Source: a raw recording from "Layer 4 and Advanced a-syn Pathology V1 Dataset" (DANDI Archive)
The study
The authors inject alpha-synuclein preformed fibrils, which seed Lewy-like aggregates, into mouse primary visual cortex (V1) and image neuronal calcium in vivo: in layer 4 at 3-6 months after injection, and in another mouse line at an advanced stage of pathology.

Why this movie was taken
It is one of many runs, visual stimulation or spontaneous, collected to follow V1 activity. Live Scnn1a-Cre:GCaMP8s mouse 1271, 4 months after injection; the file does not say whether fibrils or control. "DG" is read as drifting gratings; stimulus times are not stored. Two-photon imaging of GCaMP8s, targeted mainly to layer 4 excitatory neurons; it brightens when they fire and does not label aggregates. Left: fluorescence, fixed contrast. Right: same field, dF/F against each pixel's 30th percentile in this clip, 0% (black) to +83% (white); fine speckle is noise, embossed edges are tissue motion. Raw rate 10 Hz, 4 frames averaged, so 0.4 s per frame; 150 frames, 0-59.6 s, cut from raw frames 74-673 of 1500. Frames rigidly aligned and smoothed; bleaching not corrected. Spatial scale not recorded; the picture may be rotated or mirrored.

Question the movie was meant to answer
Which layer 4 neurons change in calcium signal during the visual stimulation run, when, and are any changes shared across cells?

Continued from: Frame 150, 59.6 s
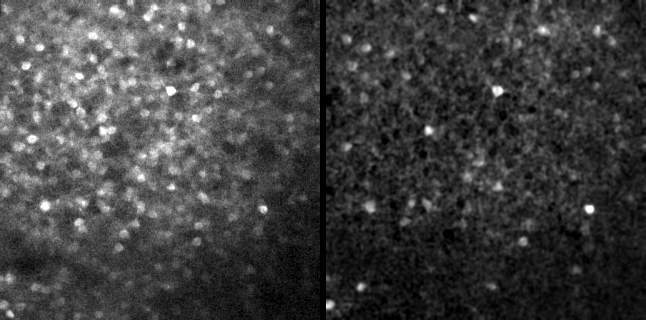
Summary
Layer 4 excitatory neurons receive thalamic and recurrent input, and inhibition keeps their firing sparse; when they spike, calcium enters and GCaMP8s brightens. Here activity had two timescales. Slowly, the number of clearly raised cells changed together: 33-40 in the first 3 s, falling to 6 by 10.4 s, about 1-13 until 40 s, up to about 20 at 43-48 s, none at 50.0 s, then 24 by 59.6 s. Within this, signals passed between small, scattered groups, and many cells fired in repeated bouts. A partly returning group appeared at 11.6-12.0 s, one pair at 14.8-16.4 s and a looser pair at 17.6-20.0 s. One mid-field neuron dominated from 50.8 s with two bouts. Plateaus of several seconds suggest continued firing, because the sensor's half-decay in mouse brain is about 200 ms [PMC10060165]. Field-wide steps in the neuropil from frame to frame were nearly uniform and also occur in other mice and in a spontaneous run. The labelled cells did not change as refocusing would require, so a change in detected light, shared neuropil signal or both could cause these steps.

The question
Partly answered. The movie shows which cells changed and when: the initial set (0-5 s), the near-lateral and lower-middle neurons (26-27 s), the mid-field neuron of 29-42 s, the dominant mid-field neuron (50.8-59.6 s), and the upper-mid and far lateral cells (59.2-59.6 s). Some changes were shared. The upper-edge and far lateral cells rose at 14.8-15.2 s and declined together after about 16.4 s. More broadly, far more cells were raised at once than independent timing predicts: up to 37 of 142 responsive cells, against about 20 by chance. The same holds in another grating run of this mouse and more weakly in a spontaneous run, so gratings may not be needed. No burst engaged the whole population. Without stimulus times, I cannot say which changes gratings caused. Motion makes weak responses uncertain, mainly at 14-15 s and 41-47 s, and treatment is unknown, so nothing can be attributed to fibrils.

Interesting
First, the dominant mid-field neuron of 50.8-59.6 s was also strong from 0 to 5 s and silent in between, but most of its early companions were not strong with it at 52.4 s; the upper-edge one rejoined only at 59.2 s. It may join different ensembles under different inputs. I am fairly sure it is the same cell; repeated trials with known stimuli would test the idea.

Second, a lower soma fired in bouts between 18 and 42 s, when few others did, and was at or below its baseline in the busy opening and closing seconds. It may be inhibited when the population is active, or simply tuned differently. A shared focal plane at both ends seems less likely, since the inactive cells look no more alike at the two ends than either does to the middle. Confidence is low; imaging inhibitory neurons at the same time would test it.

Third, the slow rise and fall of the active population could follow running or arousal. In mouse V1, locomotion increases excitatory responses during visual stimulation, similarly in layers 2/3 and 4 [PMC5030095]. Stimulus blocks could do the same. I found no regular 3-4 s rhythm in the onsets. Running speed, pupil size and stimulus logs would separate these explanations.

